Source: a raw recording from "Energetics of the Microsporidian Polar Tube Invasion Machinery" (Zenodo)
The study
The authors examine the energetics of the polar tube, the invasion apparatus of microsporidia. In this part they film live Anncaliia algerae spores in a polar tube firing (germination) assay, in media thickened with 0, 0.5, 1, 2, 3 or 4% methylcellulose, which raises viscosity; 0% is the control.

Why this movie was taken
It is one of many single-spore clips, collected so that spores can be compared across viscosities. This is spore 1 of the 1% condition. One greyscale transmitted-light channel, without fluorescent labels; the exact contrast method is uncertain. Brightness reflects refraction and focus, not a marker. Field 34.1 x 67.7 µm, 0.1524 µm per pixel; 141 frames 7.59 ms apart (about 132 per second), 0 to 1.06 s. Time 0 is only the clip start; the germination trigger, its timing and the temperature are unknown. The authors cropped the clip in space and time around one spore, which is not marked in the frames; other spores and their tubes may be in view. Light smoothing and a fixed nonlinear contrast curve that boosts faint detail were applied; no frames were dropped. No clock or scale bar is visible in the frames shown.

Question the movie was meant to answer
What, if anything, do the spores do in 1% methylcellulose during this clip, and what are the timing, extent and speed of any polar tube activity?

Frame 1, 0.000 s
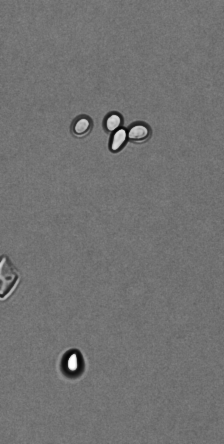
Anncaliia algerae spores are dormant, walled infectious cells, and here all five appear intact and unfired. Each holds its bright, refractile interior inside a dark rim. Three touch in a cluster, one lies just beside them, and one sits alone farther off; its stronger dark surround probably reflects a different focal height. No polar tube extends from any of them, although a tube out of focus could be missed. The angular object at the edge of the field does not look like a spore.

From other work, each spore packs a long polar tube, coiled beneath a thick chitin and protein wall and anchored at the apical end, with a posterior vacuole and the infectious sporoplasm, including its nuclei. After a trigger, pressure is thought to build, probably by osmotic water uptake, until the tube bursts through the thin apical wall, everts at its tip within a second or so, and carries the sporoplasm out, ideally into a host cell. None of these internal parts can be identified here.

The methylcellulose adds viscous drag, so the experiment asks how tube length, speed and timing respond when the spore must push through a thicker medium. An intact, bright spore does not reveal whether triggering has already begun inside it.

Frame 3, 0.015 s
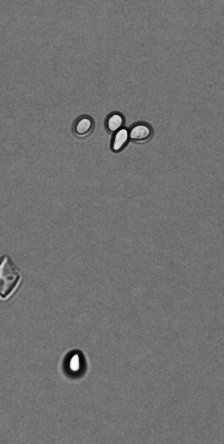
All five spores remain unfired over these 15 ms. Each keeps its bright interior, dark rim and outline, and no polar tube appears at any pole. That is no sign that they are inactive: in other work, pressure build-up before firing can leave the walled spore looking the same from outside, so these spores could be dormant or already primed.

The cluster, its neighbour and the angular debris all shift the same way by roughly 0.26 µm with their spacing unchanged, which points to stage or camera motion. The isolated spore shares that shift but moves about 0.1 µm more, partly toward its broad end. No tube is present, so this is not recoil; a spore at another height in gently flowing medium would move like this. Any later tube speed or recoil should therefore be measured relative to its own spore and against this existing drift.

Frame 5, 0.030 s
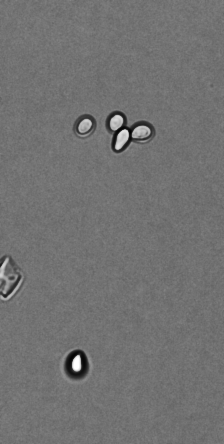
All five spores are still unfired at 0.030 s. Each keeps its bright, refractile contents and an unbroken outline, and no tube shows at any pole, so no spore has visibly discharged its contents. From other work, a spore that has emptied through its tube usually loses much of this refractility, so their brightness fits full spores, though it cannot separate dormant ones from primed ones.

The shared drift continues in the same direction, about 0.2-0.25 µm over these 15 ms (roughly 15 µm/s), and carries the clustered spores, their neighbour and the debris together, as stage motion would. The isolated spore again gains about 0.1 µm on them, so it probably lies in slowly moving medium at a different height; nothing suggests that it propels itself. Firing, if it comes, should stand out from this as a thin filament growing from one spore's pole.

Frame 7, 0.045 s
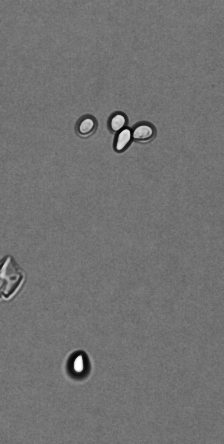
All five spores still hold their contents at 0.045 s. Each keeps its refractile interior and continuous outline, and no filament stands out from the background at any pole, so there is still no firing to time or measure. Early tube emergence could be missed if the tube were faint or out of focus. Pressure may be building behind the walls, but nothing here shows it.

The common drift continues at about 0.2 µm over 15 ms. The isolated spore again moves about 0.1 µm farther than the debris and the other spores, which adds up to roughly 0.3 µm since the clip began. Brownian jitter would not keep adding in one direction, so gentle flow acting on a spore at another height is the likelier explanation. With no tube visible, it is not recoil.

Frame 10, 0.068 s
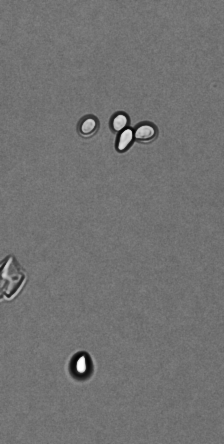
All five spores remain unfired at 0.068 s. Each keeps its refractile contents and closed outline, with no visible filament at either end, so there is still no sign of discharge. The isolated spore's tapered bright core also keeps its shape, with nothing to suggest swelling or rupture of its wall, although osmotic changes too small to resolve could be under way inside.

The clustered spores and their neighbour drift together by about 0.3 µm over these 23 ms. The isolated spore moves roughly 0.4 µm and appears to outrun the debris by about 0.1-0.2 µm, in much the same direction as the slight excess noted earlier. That repeat makes gentle flow past a spore at another height somewhat more likely than Brownian jitter or stage motion alone. The excess builds gradually, without a sudden kick, so recoil is unlikely.

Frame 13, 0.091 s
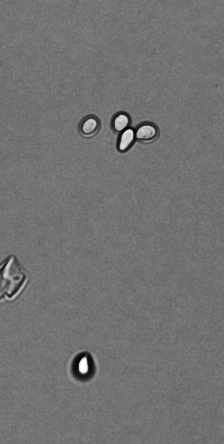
The isolated spore may be showing a first, subtle change at its narrow pole, although no spore has visibly fired. Over these 23 ms its bright core draws out into a finer tip, and a faint streak begins to cross the dark rim there, making that end look more pointed. The change builds over successive frames rather than flickering. If the narrow end is the apical pole, where the tube is anchored, this could be the wall starting to deform or the tube beginning to push through. A slight tilt or height change in this defocused spore could look the same, so only a filament growing from that pole would confirm firing.

The isolated spore again outruns the debris by about 0.1 µm, still without a sudden kick, so recoil is not established. The other four spores keep their refractile contents and closed outlines, and drift together by about 0.2 µm.

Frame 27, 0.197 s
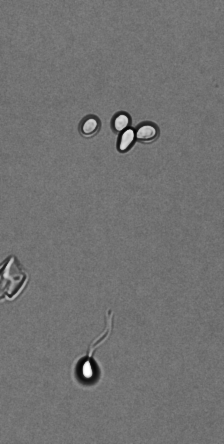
The isolated spore is firing, which confirms that the change noted at its narrow pole marked the start of germination and that this is the apical end. A nub clears the dark rim by 0.106 s and becomes a polar tube about 8 µm long by 0.197 s. Extension begins slowly, at roughly 30 µm/s, then runs at about 80-120 µm/s from 0.129 s with no sign of stalling. Bends already formed stay nearly fixed while the tip moves on, so new length is added at the tip, as eversion predicts, rather than by a finished rod being pushed out.

The spore body moves about 0.8 µm while the debris and other spores barely shift. It was, however, already drifting this way, at about 7 µm/s, before any tube emerged, and the onset of firing barely changes that pace or direction. The motion is therefore mostly continuing local flow, and recoil is not established. Its core stays bright, so most contents, probably including the sporoplasm, have not yet left. The other four spores remain unfired.

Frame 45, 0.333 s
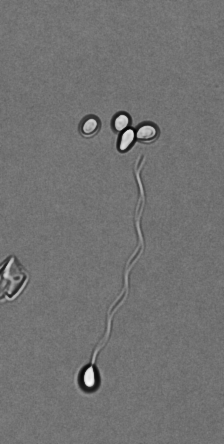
The firing spore is now in its fast phase, everting its polar tube from about 8 to roughly 35 µm along its path. The tip speeds up from about 130 to 200-270 µm/s after 0.265 s, so the internal drive, probably spore pressure, still outpaces the growing viscous load. The last step may be slower, but too slightly to call a slowdown.

New bends keep forming at the swinging tip, about every 7 µm, and remain behind it, which further supports tip eversion. Alternating focus along the tube suggests a helical path.

The spore moves back about 1.2 µm while the debris stays put, and the proximal tube slips back with it as its bends soften. This backward motion averages about 9 µm/s, faster than the 5-6 µm/s before, and the sideways drift has largely ceased. That gives the first reasonable, though modest, case for reaction to the tube's forward thrust. The smaller dark rim probably reflects changing height or tilt. The core stays bright, with no sign of sporoplasm exit. The tip nears the clustered spores, which remain unfired.

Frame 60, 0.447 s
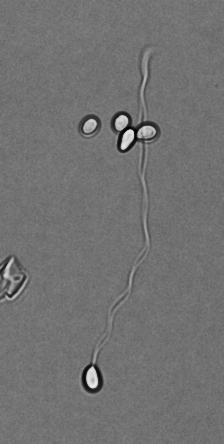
The polar tube is still everting but is now past its speed peak. It lengthens from about 35 to 52 µm while its tip slows from roughly 200 µm/s to 120 µm/s by 0.424 s and about 80 µm/s by the end. This supports the slight slowdown suspected earlier. Falling spore pressure and growing friction along the longer tube could both contribute, and the blurred, curving tip may also be climbing out of focus, which would hide some length.

The tube's path crosses one clustered spore without displacing it, so it probably passes above or below rather than piercing it. The braking continues well beyond that spore, so a collision is not needed to explain it.

The firing spore stops backing away by about 0.36 s, although the tip is still advancing at 160-200 µm/s, and then shifts only 0.3-0.4 µm sideways. Thrust at the tip therefore no longer moves the body, perhaps because drag along the long, stationary tube now holds it. Its core looks broader, with a faint grey patch toward the rear, which could be rearranging contents or a height change. No sporoplasm exit is visible.

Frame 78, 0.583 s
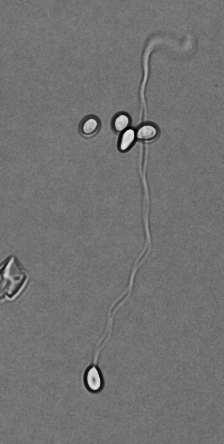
The polar tube is nearing the end of visible extension. It grows from about 52 to roughly 60 µm: the tip still covers about 100 µm/s or more until 0.492 s, then slows sharply, and after about 0.53 s it mainly curls. Falling spore pressure, drag along the long tube, or nearly exhausted tube reserves could each explain this. The distal stretch is blurred, so it probably leaves the focal plane, and some length or speed may be hidden.

That distal stretch also bends over and hooks as it swings, so the newest tube is still flexible, while the proximal bends hold their shape. Its end looks broad and diffuse, which could be defocus, a tight curl or emerging cargo; no distinct sporoplasm is visible.

Inside the firing spore, the grey patch toward the rear darkens steadily into a compact spot. This favours changing contents, perhaps posterior vacuole expansion or cargo displacement, although slow tilt remains possible. The core is still bright, so the spore has not visibly emptied. The other four remain unfired.

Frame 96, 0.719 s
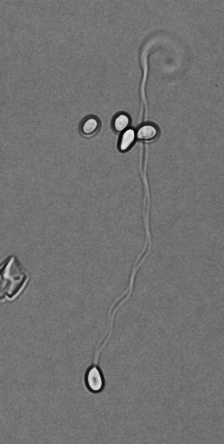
The polar tube's visible extension is coming to rest, roughly 0.6 s after its first emergence. Its distal end curls back toward the shaft at about 60 µm/s until 0.628 s, slows to about 30-40 µm/s, and barely moves after about 0.674 s. That curl covers only about 4 µm, and some of it is bending, so length rises at most from about 60 to the low 60s of µm. Eversion may be finished or stalled, but the end could still be lengthening along the optical axis.

A compact bright spot marks the tip at 0.606-0.628 s, then gives way to a dark-centred blur. A tube turning end-on and leaving focus would do this. Emerging sporoplasm is possible, but no rounded body persists or grows there, so delivery is not established.

The firing spore keeps a bright core with its grey internal spot and shifts only about 0.2 µm, with no sign of wholesale emptying. The proximal bends hold, and the other four spores remain unfired.

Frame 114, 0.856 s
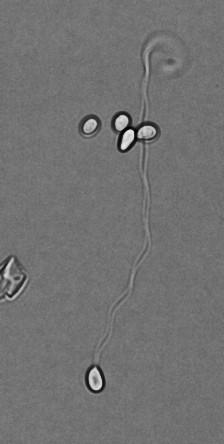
The polar tube has stopped visibly extending, but the firing spore is still changing inside. Over these 137 ms the curled end stays in place to within a few tenths of a micrometre, against more than 100 µm/s during fast eversion, so visible length holds at about 60 µm. A stall need not mean that the drive is spent: in another microsporidian, firing runs through elongation, a stasis while sporoplasm passes along the tube, and shortening after it emerges [PMC10931468]. Growth along the optical axis could also be hidden.

The stretch just before the curl drifts sideways by about 0.3-0.4 µm, while the debris stays put. That suggests weak flow or elastic relaxation rather than renewed thrust. The other bends persist.

The spore's grey spot widens by about a third and its interior dims slightly, while its outline and the unfired spores stay constant. Slow loss or rearrangement of contents fits better than a focus change, although much of the core is still bright. The dark-centred blur at the tip does not grow into a rounded body, so sporoplasm delivery remains unproven. The other four spores remain unfired.

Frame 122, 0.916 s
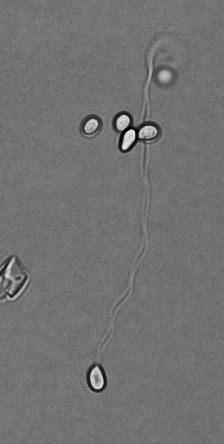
The firing spore is now very probably releasing its sporoplasm from the far end of the polar tube, about 0.2 s after visible extension stopped. Beside the curled tip, a pale patch appears at 0.893 s. By 0.901-0.909 s it is a round, bright body, and by 0.916 s it is slightly larger, with a core about 2 µm across that is much wider than the tube. Its abrupt appearance there favours expelled cargo swelling into a droplet over a drifting particle. Defocus makes its true size uncertain.

Cargo was therefore probably still moving through the tube during the apparent rest. The body lies about 2 µm beyond the earlier dark-centred blur, which fades as the curl opens slightly, so some tube growth or swinging could have been hidden.

As the body brightens, the firing spore begins to move toward the tube, by about 0.2 µm relative to the unfired spores and mostly in the last frames. This reverses its earlier retreat, so the tube is starting to pull rather than push. The spore still has a bright margin around its grey interior, so partial refractility does not rule out cargo delivery. The other four spores remain unfired.

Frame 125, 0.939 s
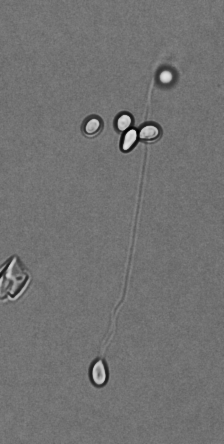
The sporoplasm is probably now outside, and the polar tube is tightening and shortening behind it. The round body at the distal end becomes brighter and sharper-edged. Its core stays about 2 µm wide, so better focus may explain this as well as further filling. It holds its place while the curl beside it fades to a faint trace rather than visibly unwinding.

The tube's middle bends flatten first, and by 0.939 s only those nearest the spore remain. The middle nearly vanishes at 0.931 s; it sweeps sideways by almost 2 µm between the neighbouring frames, so motion blur or a focus change explains this better than breaking. Afterwards the shaft looks thinner, as expected of an emptied tube.

The spore moves about 0.8-0.9 µm toward the tube, reaching roughly 60 µm/s, while the debris stays put. This indicates tension, not thrust. The path between it and the clustered spores shortens by nearly 2 µm, more than losing the bends alone would give. Polar tubes first reach full length and then shorten once sporoplasm is released [PMC10468886]; elastic relaxation as cargo and pressure leave is a plausible cause here.

The firing spore's core stays bright around its grey spot, and the other four remain unfired.

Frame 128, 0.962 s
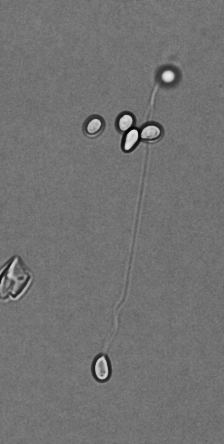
The polar tube is still drawing in behind its released cargo, but the pull is fading. After allowing for a shared sideways drift of 0.2-0.3 µm, the firing spore advances about 0.7 µm toward the tube, slowing from roughly 50 µm/s to 10-15 µm/s. That decay fits elastic tension relaxing against viscous drag. The bends nearest the spore remain as it closes in, so straightening alone would not explain the approach; tube shortening probably contributes, though tilt could too.

The presumed sporoplasm stays round, about 2 µm across, and almost fixed relative to the other spores. The distal tube swings in to meet it while the old curl fades to a trace, which suggests that the cargo remains attached to the tube and is no longer visibly growing.

Inside the firing spore, the grey spot spreads into an elongated grey zone with darker specks, leaving a bright margin. Loss or rearrangement of contents after delivery is likely, though focus may contribute; the spore still does not look empty. The other four remain unfired.

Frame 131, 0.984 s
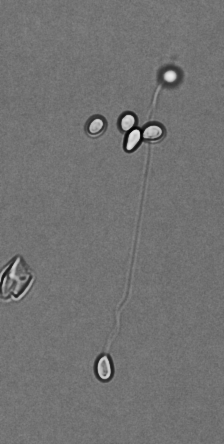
The polar tube's pull has paused, leaving spore, tube and released cargo nearly at rest relative to one another. All of them shift sideways by about 0.3-0.4 µm along with the unfired spores and the debris, so this is stage motion or bulk flow. Against that shared drift the firing spore advances by no more than about 0.1 µm, down from roughly 0.7 µm in the previous interval. The tension pulling it forward has either largely relaxed or is momentarily balanced by drag or by something holding the spore; this short a rest cannot tell them apart. The bends nearest the spore persist, so the whole tube has not been pulled straight.

The presumed sporoplasm stays round with a core about 2 µm wide, at the end of the distal tube, showing no further growth. Because everything drifts together, this continued contact does not prove attachment.

The firing spore keeps its elongated grey zone inside a bright margin, which fits contents lost or rearranged, without visible collapse of its wall. The other four remain unfired.

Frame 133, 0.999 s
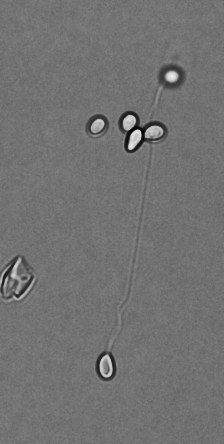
The firing spore is again being drawn toward its released cargo, so the polar tube still holds tension. After allowing for the roughly 0.2 µm sideways drift shared with the debris and the unfired spores, it advances about 0.27 µm in 15 ms, or 15-20 µm/s, well below the roughly 50-60 µm/s of the initial pull. Most of this comes in a single frame step, so the motion resumes abruptly rather than as a smooth creep. Residual elastic tension relaxing against the viscous medium is the probable cause, and a brief hold on the spore that then gave way could explain the stop and start.

The bends nearest the spore remain, while the presumed sporoplasm stays round, about 2 µm across, and keeps its place at the tube's end. It shows no clear growth, so visible delivery appears complete. The distal tube looks fainter, more likely from a height change or emptying than from detachment.

The firing spore retains its grey interior inside a bright margin, with no visible wall collapse. The other four remain unfired.

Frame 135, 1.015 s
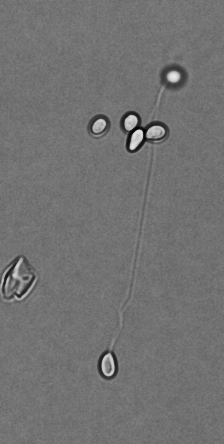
The firing spore is still moving slowly toward its released cargo, as remaining tension in the polar tube is spent against the viscous medium. After removing the roughly 0.25 µm sideways drift shared with the debris and unfired spores, it advances about 0.15 µm in 15 ms, or 10 µm/s, slower than in the previous interval. A brief stop in the middle of the interval suggests an uneven pull. Two successive advances in the same direction make real motion much more likely than jitter. The bends nearest the spore persist, perhaps slightly softened, so the tube has not been pulled straight.

The presumed sporoplasm remains a single round body about 2 µm across at the tube's end, without clear growth, spreading or separation. It therefore looks stable in the medium for the roughly 0.1 s since it appeared, though its shared drift with everything else cannot prove attachment. The firing spore keeps its grey interior and wall outline, and the other four remain unfired.

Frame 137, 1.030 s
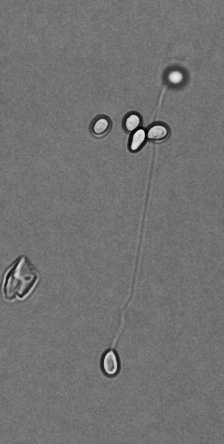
The polar tube is still under tension and is now drawing the firing spore forward faster, so the pull comes in steps rather than simply fading. After removing the sideways drift of about 0.25 µm shared with the debris and unfired spores, the spore advances roughly 0.35-0.4 µm in 15 ms, or about 25 µm/s, against about 10 µm/s before. The bends nearest the spore visibly flatten at the same time, as a pull along the shaft would produce. Those bends hold only a few tenths of a micrometre of slack, so straightening cannot supply much of this approach and in-plane shortening of the tube probably supplies more. Uneven release, for example as a resistant bend or a contact gives way, is a guess at why the pull picked up; a slight tilt could add to it.

The presumed sporoplasm stays round, with a core about 2 µm wide, and barely moves relative to the unfired spores, so the spore end is doing most of the moving. The spore keeps its grey interior and wall outline, and the other four remain unfired.

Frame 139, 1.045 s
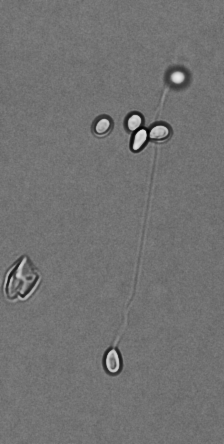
The polar tube keeps pulling its emptying end and its spore together, more slowly than in the last interval. After removing the roughly 0.3 µm sideways drift shared with the debris and unfired spores, the firing spore advances about 0.2-0.25 µm in 15 ms, or about 15 µm/s, against about 25 µm/s before. This continuation makes the renewed pull unlikely to be a one-frame tilt or jitter.

The bends nearest the spore flatten further, the kink sliding sideways toward the line between spore and cargo, as tension along the shaft would do. Little slack is left in them, so straightening explains only a small part of the approach; tube shortening probably contributes more, though tilt cannot be excluded. Elastic relaxation against the viscous medium remains the probable cause.

The presumed sporoplasm stays round, about 2 µm across, beside the tube's end. It may edge toward the spore by less than 0.1 µm, too little to prove attachment. The spore keeps its grey interior and wall outline, and the other four remain unfired.

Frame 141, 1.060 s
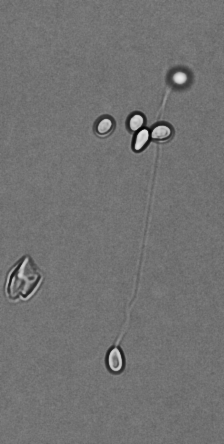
The polar tube is still drawing its two ends together as the clip closes. After removing the roughly 0.3 µm sideways drift shared with the debris and unfired spores, the firing spore advances another 0.15-0.2 µm in 15 ms, or 10-15 µm/s. The presumed sporoplasm edges about 0.1 µm the other way, toward the spore. Repeating the hint of the last interval, this modestly favours cargo still held by the tube, though each step is near the measurement limit. The bends nearest the spore soften only slightly, so elastic relaxation against the viscous medium is unfinished.

Overall, one of five spores fired: its tube emerged near 0.1 s, peaked at about 200-270 µm/s and reached the low 60s of µm over about 0.6 s. Probable cargo appeared near 0.9 s as a round body about 2 µm across, followed by recoil. The spore keeps its wall outline and grey interior; the other four remain unfired. A single spore cannot show what 1% methylcellulose changed.

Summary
*Anncaliia algerae* spores infect by everting a coiled polar tube, probably under osmotic pressure, and passing sporoplasm through it. One of five spores fired. Its narrow apical pole sharpened at 0.091 s and a tube cleared the rim by 0.106 s. Eversion started slowly, then reached 200-270 µm/s after 0.265 s, with new bends forming at the tip while older ones stayed behind. It slowed from about 0.4 s and visibly stopped near 0.67 s, with its end curled. During the stall the spore's interior went on turning greyer. Around 0.893 s a round body appeared at the distal end, probably sporoplasm, with a core about 2 µm wide by 0.916 s. The spore began moving toward the tube within about 20 ms. The tube then straightened, looked thinner and drew the spore forward, fastest near 0.94 s and then in uneven steps until the clip ended at 1.060 s. The path between the spore and the clustered spores fell from about 35 to 31 µm, of which the lost bends explain only about 1 µm. The curled end mostly faded, so the roughly 42 µm still traceable from spore to cargo at the end is not a measure of total tube length.

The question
The movie clearly shows whether and when this spore fired, but it only partly gives extent and speed, and not the effect of viscosity. The 0.091 s frame shows the likely onset, 0.106 s the first tube, and 0.197-0.447 s the fast phase and start of slowing. Visible extension took about 0.6 s and reached about 60 µm. Peak speed was about 200-270 µm/s. Probable cargo appeared at 0.893-0.916 s, roughly 0.8 s after emergence. Defocus near the curled tip could hide length, so these are in-plane values. The other four spores stayed unfired. Comparing many spores across methylcellulose concentrations is needed to judge viscosity.

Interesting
1. Cargo appeared about 0.2 s after visible extension stopped. In another microsporidian, firing passes through elongation, a stasis while sporoplasm travels, and shortening after it emerges [PMC10931468]. Residual pressure may keep driving sporoplasm through a fully everted tube here too. A second spore in 1% methylcellulose also produced a round body only after a long slow phase. I am moderately sure of the delay, less of its cause, because axial growth could be hidden. Fast volumetric imaging with labelled nuclei would show whether cargo moves during the pause.

2. The tube held its bends while apparently at rest, then straightened and pulled the spore about 3 µm forward after cargo appeared. Cargo and pressure may hold an elastic tube extended. The pull is clear and exceeds what straightening gives; the total shortening is uncertain because the distal curl faded. The spore's own retreat during firing is weaker evidence for thrust, since it was already drifting that way before the tube emerged. Three-dimensional tracking of a labelled tube wall would separate shortening from tilt.

3. A grey spot inside the spore was visible by 0.447 s, widened slowly through the stall, and nearly doubled in area between 0.90 and 0.96 s as the presumed cargo appeared, while the unfired spores did not change. This ties the body outside to contents leaving this spore. Whether the grey zone is an expanding posterior vacuole remains a low-confidence guess, since the spore's focus changed early in firing. Membrane or vacuole dyes, timed against cargo exit, would test this.

